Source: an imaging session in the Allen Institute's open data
# A motionless grating, a moving picture in visual cortex

A mouse looks at a pattern of stripes that does not change for up to a minute and a half. One might expect its visual cortex to respond briefly and then lose interest. In this animal it did not. A band of neurons stayed active for many seconds, then fell quiet within a fraction of a second as another band took over. Across the hour these bands filled out a continuous ring of activity patterns. This happened under vertical stripes. Under horizontal stripes the active cells never handed over.

The likeliest explanation is that the cells report where the stripes fall on the retina, and that the mouse shifts its eyes sideways. The strength of their report was just as restless. It swelled before the mouse licked and sank into lulls and a 3.7 Hz beat when the mouse sat still.

## The circuit and the experiment

Primary visual cortex receives signals from the eye by way of the thalamus, mainly in layer 4, and passes them up to layers 2 and 3. Many of its neurons prefer edges of one orientation. Simple cells also need the light and dark bars to lie in particular places, a property called phase selectivity. Complex cells accept bars anywhere in their receptive field.

This Allen Institute session followed 2,917 neurons for an hour in one three-month-old male mouse. They lay in eight planes, each 400 µm wide, from layer 1 at 34 µm deep to about the top of layer 4 at 302 µm. Excitatory and inhibitory neurons alike carried a calcium indicator, jGCaMP8s, concentrated in the cell body. Activity is given as percent change in fluorescence (ΔF/F), sampled 9.5 times a second.

The mouse was head-fixed on a wheel, at an early stage of learning to lick for water when a grating changed orientation. A stationary grating stayed on screen, with no blanks, until another at right angles replaced it. This happened 272 times, 15 of them with free water. Early licks postponed the change, so gratings lasted from 7 to 91 seconds, typically 9.

There were four gratings: by the usual convention, two vertical (0° and 180°) and two horizontal (90° and 270°). I call the members of a pair twins. Twins share an orientation and appear to have their light and dark bars roughly exchanged. That is an inference from the responses, because the images were not available. Nor was eye position.

## Twin gratings drive different cells

Between 2 and 6.5 seconds after a change, 89% of neurons still distinguished among the gratings, where chance would give 1%. The figure was 79% after allowing for movement, licking, slow drift, overall activity and the glow of surrounding tissue. Many preferences were slight: the grating explained over a quarter of the trial-to-trial variation in only 23% of cells. The 270° grating was the favourite of 43% of selective cells, for reasons this session cannot settle.

Orientation alone described the cells poorly. On trials not used to choose them, 1,415 well-tuned cells averaged 16.5% ΔF/F for their preferred grating, 4.8% for its twin and 3.0% for the other orientation. Fewer than a quarter kept even half their response when shown the twin. Most of the cells that sustain a response therefore behave like simple cells, probably because their light-driven and dark-driven inputs come from separate patches of the retina.

The population gave away the orientation in essentially every half-second sample after the first second, and it told the horizontal twins apart equally well. Yet it mistook the 0° grating for its twin 28% of the time, and made the reverse mistake 11% of the time.

## Under vertical stripes, activity jumps around a ring

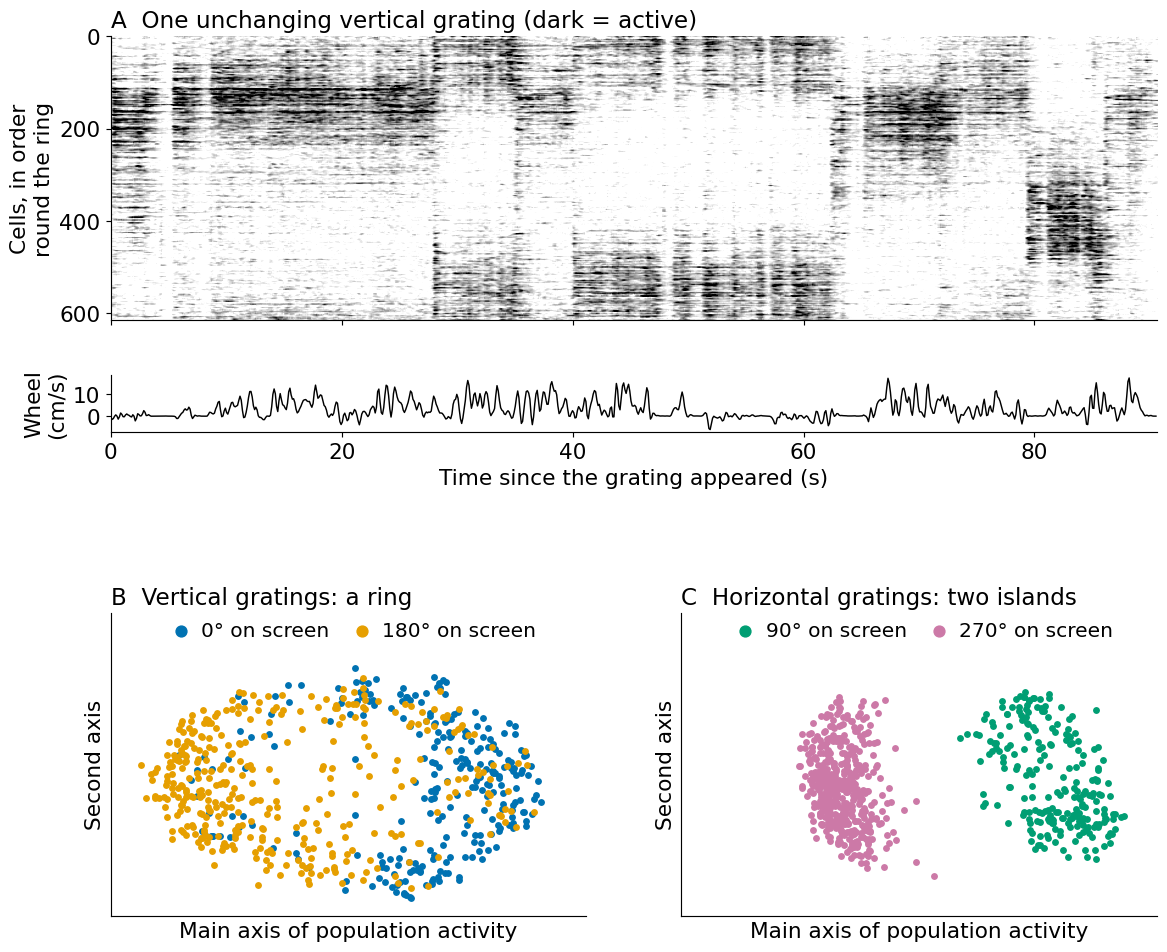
*Figure 1. A: 615 neurons during the longest vertical grating. The top and bottom rows are neighbours on the ring. B, C: each dot is one second of population activity, from the more active half of the session's seconds. Similar patterns lie close together.*

Those mistakes arose because the wrong cells really were active. During vertical gratings, the cells that normally preferred the twin were the more active group 25% of the time. During horizontal gratings this was so 0.2% of the time. The two vertical groups clearly exchanged the lead 31 times, in 19 of 136 presentations, with no change recorded on the screen. Sixteen exchanges took about 0.4 seconds or less. The horizontal groups never made such an exchange, although the mouse moved about as much during both.

The two vertical groups were opposite sides of a continuum. Patterns under vertical stripes formed a ring with a nearly empty centre, while those under horizontal stripes formed two islands. For 615 cells, position on the ring explained more than a fifth of their variation in activity. Cells above and below 200 µm, taken separately, agreed on that position to a median of 6° out of the ring's 360°, against 81° when their times were mismatched. The position usually moved only about 5° from one second to the next, with occasional large jumps.

A ring is what phase-selective cells should produce if stripes slide across the retina, since a shift of one full stripe cycle restores the original image. A sideways eye movement slides vertical stripes and leaves horizontal ones unchanged. Other work shows that head-fixed mice make mainly horizontal saccades, averaging 10–20° of visual angle, which accompany attempts to turn the head (Meyer and colleagues, Current Biology, 2020).

Two further observations fit. All 19 exchanges faster than a second came within about half a second of a wheel movement, against 68% expected by chance, or 85% among moments of strong activity, when exchanges are easiest to see. They did not cluster at the starts of trials, when the task software might have redrawn the screen. Also, the ring position carried over across an intervening horizontal grating. When the same vertical grating returned, activity resumed a median 32° from where it had left off. When the twin came instead, it resumed 148° away. Each grating's usual place on the ring would alone give about 72° and 116°. A gaze held in place predicts this, whereas a circuit that simply returned to its last state would not make the half turn.

Eye movement remains an inference. Movement of the brain under the microscope is a poor alternative, because it would not spare horizontal gratings, and neighbouring cells had almost unrelated places on the ring.

## Cells keep their places while their apparent preferences change

Of 1,140 cells well tuned in the first half hour, 96% preferred the same orientation in the second and 88% the same grating. Switching to the twin was about three times as common among vertical cells as among horizontal cells, 17% against 5%.

That looks like unstable tuning, but measured against the ring the cells hardly changed. The preferred ring position of 643 cells shifted by a median of 6° between the two halves, and none shifted by as much as 45°. What changed was the part of the ring that each grating evoked. The twin's cells led for 47% of vertical viewing in the first 20 minutes and for 10% in the last 20. Much of the apparent drift may thus be a change in where the mouse was looking.

Ring cells were concentrated deep. They made up 37% of neurons at 225–264 µm, 27% at 302 µm, 3–7% at 72–111 µm and none of the 71 cells in layer 1. Much of this reflects weaker signals above: among cells with the strongest signals, the gap narrowed to 52% at 225–264 µm against 24% at 72–111 µm. Phase selectivity itself did not sharpen towards layer 4. Of cells preferring horizontal stripes, 73% at 72–111 µm lost over half their response when shown the twin, as did 80% at 225–264 µm and 60% at 302 µm.

## The response barely fades, and it leaves a negative behind

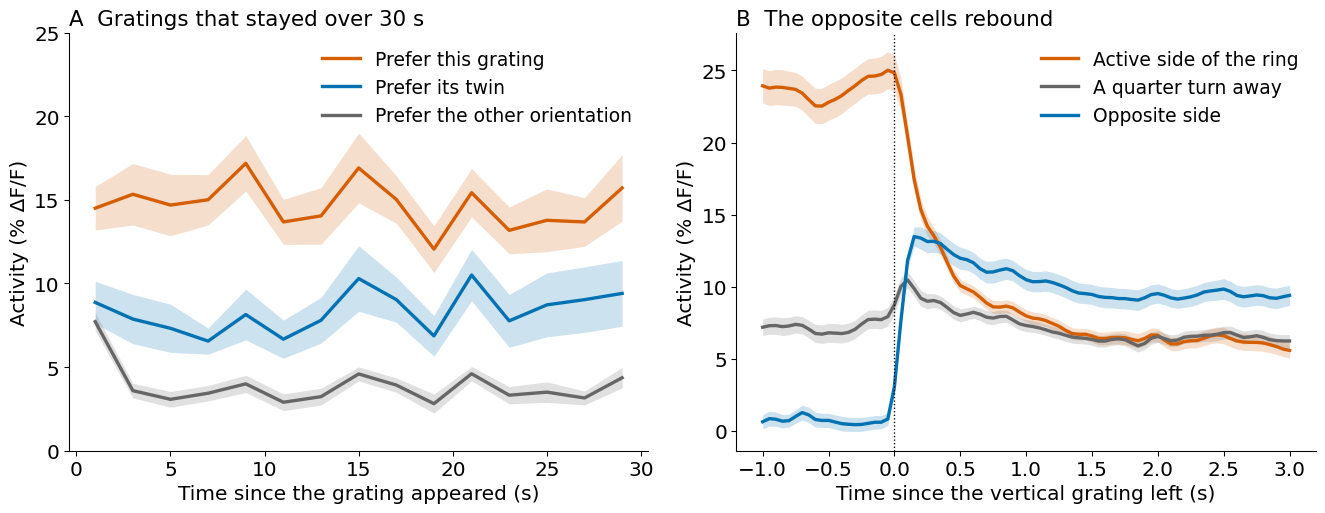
*Figure 2. A: mean activity during the 19 longest presentations. The twin's cells are raised partly by the exchanges under vertical stripes. B: ring cells as a horizontal grating replaces a vertical one, grouped by where activity lay beforehand. Bands are standard errors.*

Cells that preferred a new grating began with a burst of inferred spiking about twice their later level. After that they adapted very little. In the 19 presentations longer than 30 seconds, they exceeded cells of the other orientation by 11.7 points of ΔF/F at 2–4 seconds and by 10.7 points beyond 30 seconds. These presentations were long because the mouse kept licking, so its movements may have helped keep the response alive.

The strongest responders to the change were largely different cells from the strongest sustainers. Of the top tenth at onset, only 25–36% were in the top tenth later, although 67–74% were again top at onset on other trials.

Part of the onset response was in fact a response to the old grating's departure. While a vertical grating was on, cells on the far side of the ring sat at 0.6% ΔF/F, well below their usual 6% under horizontal stripes. When it left, they leapt to 13% within about 0.2 seconds and were still at 9% three seconds later. Cells a quarter turn away rose only from 7% to about 10%. Inferred spiking flipped to the opposite half of the ring on 133 of 136 such changes.

Horizontal gratings showed the counterpart: the departing grating's twin cells rose from 2.7% to 8.9%. Some of that is a general response to any change. But when the last grating of the session gave way to a presumably blank screen, its twin's cells jumped from 6% to 29%, more than any other group, although its own cells also rose, from 9% to 21%.

The cortex thus briefly represents the negative of what has gone, much like an afterimage. A patch of retina adapted to a dark bar should treat that bar's removal as brightening. Rebound from inhibition between cortical cells of opposite phase could do the same, and these data do not separate the two.

## The picture strengthens just before the mouse licks

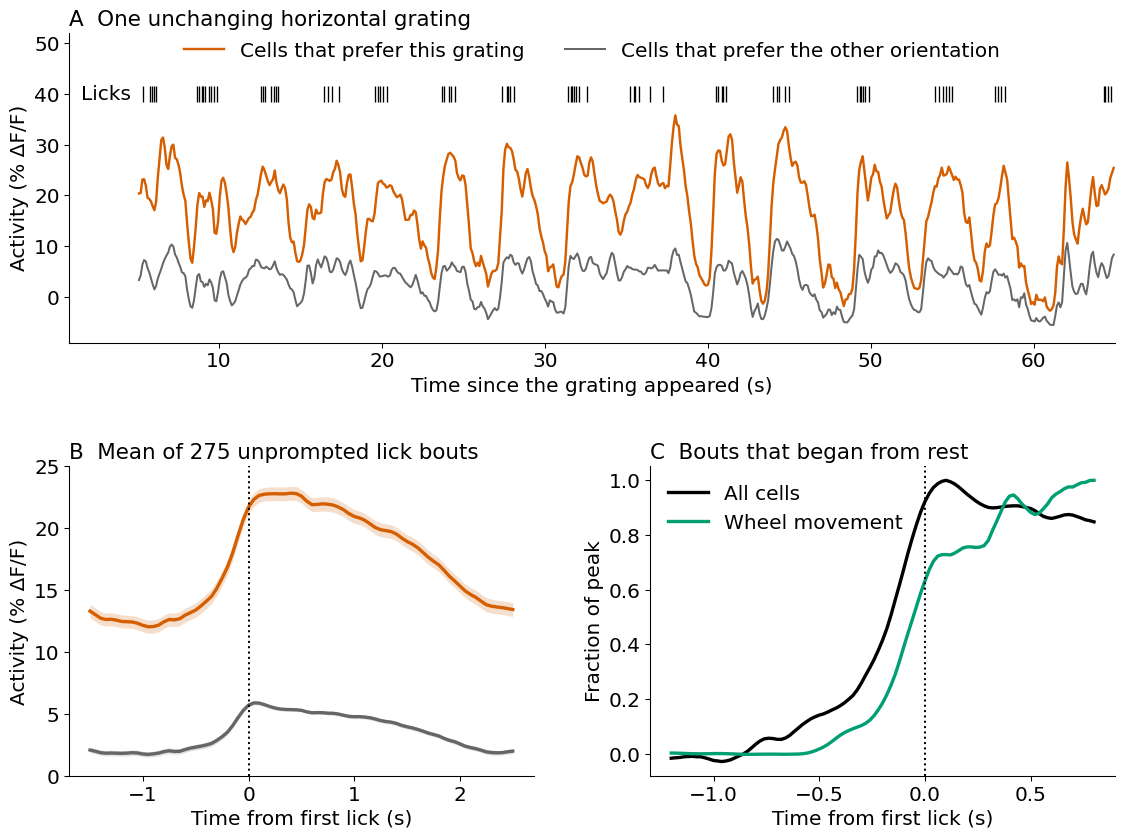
*Figure 3. A: cells tuned to the grating on screen rise and fall with bouts of licking. B: the average around the first lick, in the same colours. C: cortical activity and wheel movement both begin before the lick. The gap between them is within the recording's timing error.*

Early in the session the mouse licked in bouts about every four seconds, whatever the screen showed. Around 275 unprompted bouts, each at least four seconds after a change, mean activity rose from 4.2% to 9.1% ΔF/F. Activity rose significantly in 73% of neurons and fell in 1%. Fewer cells rose near the surface, 46% both in layer 1 and at 72 µm. The population's peak rise, 5.3 points, exceeded the 3.6 points that followed a real change of grating, though it started from a lower trough.

The rise was a fifth complete 0.34 seconds before the tongue touched the spout, and half complete 0.16 seconds before. The wheel began to move at nearly the same time. The imaging can make activity look up to 0.1 seconds early, so the cortex cannot be said to lead the body.

Cells that already represented the grating gained the most. They rose 9.9 points, while cells of the other orientation rose 3.5, so the gap between them widened by 60%. The surge was nonetheless broad, and the well-tuned cells preferring that grating carried only about a quarter of it. The tissue surrounding the two groups brightened equally, which rules out stray light as the source of the difference.

This was not a signal specific to licking. Sixty-three wheel movements with no lick brought a similar rise, from 4.1% to 10.1%. Movement and arousal are known to amplify visual responses in mice, through neuromodulators, disinhibition and changes in the thalamus. Here such amplification seems to switch on with each small action. Small eye movements that refresh the retinal image could add to it. The similar gain under horizontal stripes argues against sideways saccades as the main cause.

## Stillness brings lulls and a beat that is strongest deep

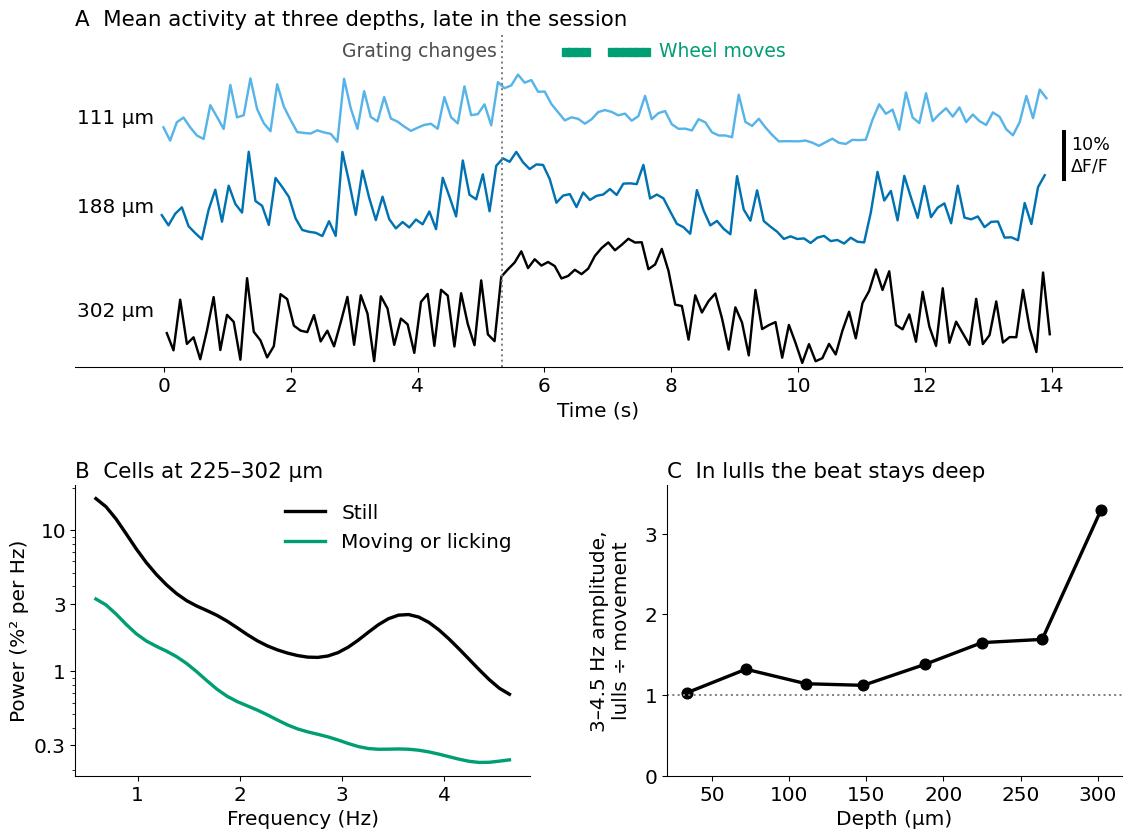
*Figure 4. A: the deepest plane beats steadily, while upper planes join on some cycles only. B: the peak near 3.7 Hz is present only in stillness. C: during lulls, the beat is largely confined to the deepest cells.*

Between movements, the whole population repeatedly sank to a mean below 2% ΔF/F. There were 498 such lulls of at least half a second, typically lasting about one second. They filled 31% of still time, 2% of licking time and 0.2% of running time. Cells preferring the current grating dropped from 19% to 5%. Even so, orientation remained readable in the quietest tenth of the session.

Stillness also brought a rhythm peaking at 3.7 Hz, with seven times the power in that band as during movement, while slower fluctuations grew about threefold. Rhythmic episodes grew from about 15% of the first 20 minutes to 35% of the last. The mouse was still more often by then, but the rhythm's share of still time also grew, from 28% to 44%.

During lulls, the beat at 302 µm was 3.3 times its size during movement. At 188 µm and above, the ratio was only 1.0–1.4. Lulls by definition leave out large bursts, and over all still time the beat reached every plane, with ratios of 2.7 at 302 µm and 1.2–1.7 in the upper ones. The input layer seems to keep pulsing while the layers above it follow only some cycles.

Breathing can shake the brain at similar rates, but this beat depended on the stimulus. It was 1.7 times larger in cells viewing their preferred grating than in the same cells viewing the other orientation, while the surrounding tissue showed almost no difference. It also stopped for the 18 seconds of blank screen at the end, though the wheel stayed still. Of equally long late stretches with a grating, 98% contained an episode. That is a single event, and the blank may simply have roused the mouse.

Electrical recordings have described a 3–5 Hz rhythm that reduces visual responses in awake mice (Einstein and colleagues, Journal of Neuroscience, 2017) and have tied it to the loop between thalamus and cortex (Nestvogel and McCormick, Neuron, 2022). Its origin is still debated. The depth profile here fits thalamic bursts arriving in layer 4, but neither the thalamus nor the deeper layers were recorded.

## The cortex registers the changes that the mouse lets pass

The mouse earned water on 68 of 257 scored changes, falling from 29 of 43 in the first 20 minutes to 9 of 116 in the last. Much of its early success was luck. It caught 67% of those early changes, but licked as promptly at about 48% of unchanged moments matched for time since the last lick. That excess is reliable, so the change did influence it. The figures were 31% and 19% in the middle 20 minutes, and 8% and 3% in the last, a margin resting on very few licks. The task's own few sham changes, with licks on 6 of 32, were not enough to show any detection.

The cortex hardly ever missed. Within about 0.3 seconds, the population pattern identified all 68 rewarded changes and 185 of the 189 missed ones. It gave false alarms at 1.5% of unchanged moments and at 1.5% of unprompted licks. The surge before a stray lick therefore does not resemble a falsely seen change. Large jumps around the ring partly did, raising a false alarm on about 60% of 39 occasions.

The change pattern was about a tenth weaker on misses, which could reflect either attention or the first stirrings of movement on hits. Mean activity just after the change was alike on misses and on hits with licks later than half a second. It diverged only around the lick. Lulls did not explain failure either: the mouse caught about a quarter of changes whether or not they arrived during one. Its limits probably lay downstream, in a half-learned rule and waning thirst.

## What this adds up to

In this one mouse, the upper layers of visual cortex kept a lasting, phase-specific copy of a stationary pattern. The animal's own behaviour appears to have set both which cells carried the copy and how strongly. Orientation stayed readable through the jumps, surges and lulls, even when the vertical twins did not, and orientation is what the task rewards. My guess is that learning this task requires downstream circuits to pool cells from all around the ring, so that a shift of gaze is not taken for a change in the world.

